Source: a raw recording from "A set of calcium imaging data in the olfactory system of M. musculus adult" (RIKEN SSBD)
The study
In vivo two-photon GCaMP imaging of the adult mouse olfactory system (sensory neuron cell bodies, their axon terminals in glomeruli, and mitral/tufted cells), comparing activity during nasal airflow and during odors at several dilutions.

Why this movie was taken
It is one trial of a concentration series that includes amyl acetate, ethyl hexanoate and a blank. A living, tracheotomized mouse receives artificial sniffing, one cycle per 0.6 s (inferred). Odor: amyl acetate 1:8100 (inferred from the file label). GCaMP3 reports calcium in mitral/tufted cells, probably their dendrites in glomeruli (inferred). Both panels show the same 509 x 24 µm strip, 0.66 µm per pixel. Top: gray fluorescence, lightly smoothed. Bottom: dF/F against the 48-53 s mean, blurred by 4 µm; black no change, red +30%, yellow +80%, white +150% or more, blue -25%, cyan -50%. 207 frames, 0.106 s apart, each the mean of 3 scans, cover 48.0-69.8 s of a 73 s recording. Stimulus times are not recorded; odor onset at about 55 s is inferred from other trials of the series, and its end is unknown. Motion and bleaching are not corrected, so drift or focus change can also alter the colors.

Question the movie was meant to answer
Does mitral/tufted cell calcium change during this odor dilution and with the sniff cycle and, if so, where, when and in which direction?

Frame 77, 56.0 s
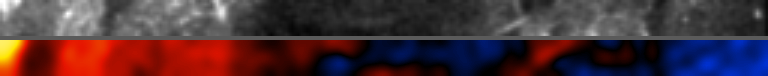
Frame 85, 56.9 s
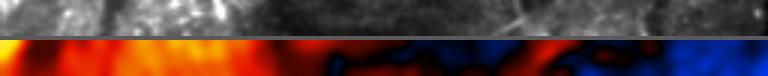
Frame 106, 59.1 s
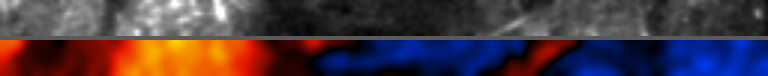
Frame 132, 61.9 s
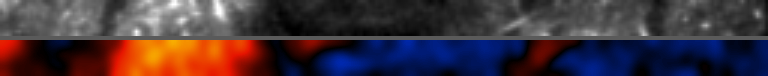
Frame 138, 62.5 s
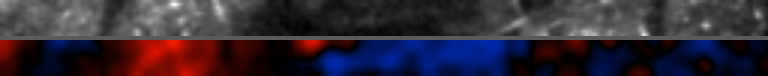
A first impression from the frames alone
An odor-excited glomerulus moves to beat about half a sniff cycle away from its neighbour. Before odor, both patches rise and fall together once per sniff. During the response the second patch swings between about 40% and 60-65% and peaks when the outermost tufts are low (for example 57.4, 58.1, 59.1 s). The notes report no such shift in the blank and the same shift at 1:2700. From other work, odors can change the sniff phase of mitral/tufted firing. Here the inference is that a modest rate response comes with a large timing change in one glomerulus while its neighbour keeps its own phase. Weaker receptor binding, early inhibition or slow calcium kinetics could set it.

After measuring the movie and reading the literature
Odor flips one glomerulus's sniff rhythm
In one smell-processing unit of one mouse's brain, amyl acetate moved the once-per-sniff calcium peak by almost half a sniff in each of three trials at different odor strengths, an effect that the study this film most likely comes from appears to have been written to show.

No airflow trace, sensory-terminal recording or repeat trial is available, so what follows concerns one glomerulus in one mouse, and its cause is untested.

Before odor, glomeruli along this strip brighten together once per artificial sniff. Amyl acetate breaks that unison. In the second patch the rhythm almost vanishes as odor arrives and returns within about a second, larger, with its peak 0.44 cycle (264 ms) from where it was. All 21 odor cycles examined in three amyl acetate trials are flipped; none of 33 pre-odor, 24 post-odor, or 52 blank and ethyl hexanoate cycles is. Only the tiles covering this patch flip. The colour panel agrees, including the reader's 40-60% swing and peak times.

The lag is similar, though not identical, at 1:8100, 1:2700 and 1:100 (+0.44, +0.41, +0.45). Excitation alone is not enough: the outermost edge with amyl acetate and patch C with ethyl hexanoate are strongly excited, yet advance only by about 0.2 cycle.

Artefacts fail. Detrending, background subtraction and clock error leave 0.41-0.48 at 1:8100. A slow rise on an unchanged rhythm, the reader's own refutation, gave no plateau shift in 24 of 24 simulations. Averaging three scans cannot shift one patch against others in the same frame. Against me: sniff-locked image shift in this patch rises during odor, but only to 0.1 pixel; axial motion could not be measured; and the reference patches are very weak during odor.

Part of the reading is wrong. The outermost patch does not keep its phase: its edge advances in all three trials. The two patches end about 0.35 cycle apart, and at 1:100 their anticorrelation is weak. Nor is the second patch's response modest.

Odor-evoked phase shifting of an airflow-driven rhythm fits best. Late sensory drive and early inhibition both remain possible; initial suppression and a late surge at 1:100 lean towards inhibition. 'Later by 0.44' and 'earlier by 0.56' cannot be separated.

None of this looks new. The record names no paper, but the data match Iwata, Kiyonari and Imai 2017, 'Mechanosensory-based phase coding of odor identity in the olfactory bulb', seen only through citations. The file label points to a Figure 6/S6 concentration series; that the paper reports concentration-invariant shifts is recalled, not read. The nearest paper opened, PMC3432043, reports odor-changed respiratory patterns in single rat cells. The movie is a clean example of what appears to be the source study's main result.

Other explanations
1. Slow rise added to an unchanged rhythm through GCaMP3 kinetics or saturation (the reader's refutation): <2%. 24 of 24 simulated settings gave plateau lags of 0.002 cycle or less and onset lags below 0.05; B's real slow envelope multiplied by the real blank rhythm gave -0.015. Against full closure: it is a simple model, not measured GCaMP3 kinetics.
2. Motion or focus locked to the pump: <3%. In-plane locked shifts are about 0.1 px, but in B they rise from 0.018 to 0.105 px during odor, which runs against my reading; too small to invert a whole 53 um patch in 39 of 40 blocks. Axial motion was not measurable; odor specificity and single-patch confinement argue against it.
3. Pump phase slip at odor onset: <1%.
4. Averaging, scan timing, display or crop: <1%. Each frame is the mean of 3 scans (0.106 s, 5.7 frames per cycle); averaging can damp but not shift one patch against others in the same frames. The panels are a single imaged strip. Two display panels, two detrendings and background subtraction agree.
5. Lateral inhibition from odor-driven neighbours versus late sensory input: both open, untested.
6. Switch of the dominant cell type (early tufted to late mitral) in the glomerular signal: open, untested.

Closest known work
Nearest overall: Iwata et al. 2017 (no PMC id found, not opened): apparently the same data and claim.
Nearest that I opened: PMC3432043. Same: odor changes the respiration-related pattern type of some rat mitral/tufted cells, and inverted (suppressive) patterns are attributed to lateral inhibition from neighbouring glomeruli. Differs: intracellular recording of single cells, no concentration series, no glomerulus-wide signal.
What is left as new against the opened papers: the glomerulus-wide 0.41-0.45 cycle shift across three dilutions; against the presumed source paper, probably nothing.
Others opened (passages only):
- PMC12506969: cites the source for mechanosensory phase coding; own work on airflow discrimination.
- PMC7378796: sniff-locked calcium without odor; no odor-evoked flip.
- PMC8059884: timing of glutamate drive varies by odor and glomerulus and may set output timing; no antiphase switch in passages read.
- PMC3610170, PMC6597857, PMC3027679, PMC12236928, PMC9008203: related timing; not this event in passages read.

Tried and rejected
- Motion: registration; in-plane locked shift about 0.1 px. Axial motion untestable.
- Kinetics, slow rise, saturation: 24 simulations and a real-data surrogate, no phase change.
- Detrending, background and clock error: lag stays 0.41-0.48 at 1:8100, 0.39-0.48 over all three trials.
- Clock slip: no.
- Display scaling: both panels agree on phase; gray amplitudes depend on display black level, so only colour percentages are compared with the reader's.
- 'The neighbour keeps its own phase': rejected in 3 of 3 amyl acetate trials.
- Gradual drift: not seen; the rhythm collapses, then re-emerges.
- The 'blank' is not silent: x=30-100 rises by about 60-80% from 55.2 s and D falls, so residual odor or a valve cue is likely; B's phase there is unchanged (0 of 7 cycles flipped).

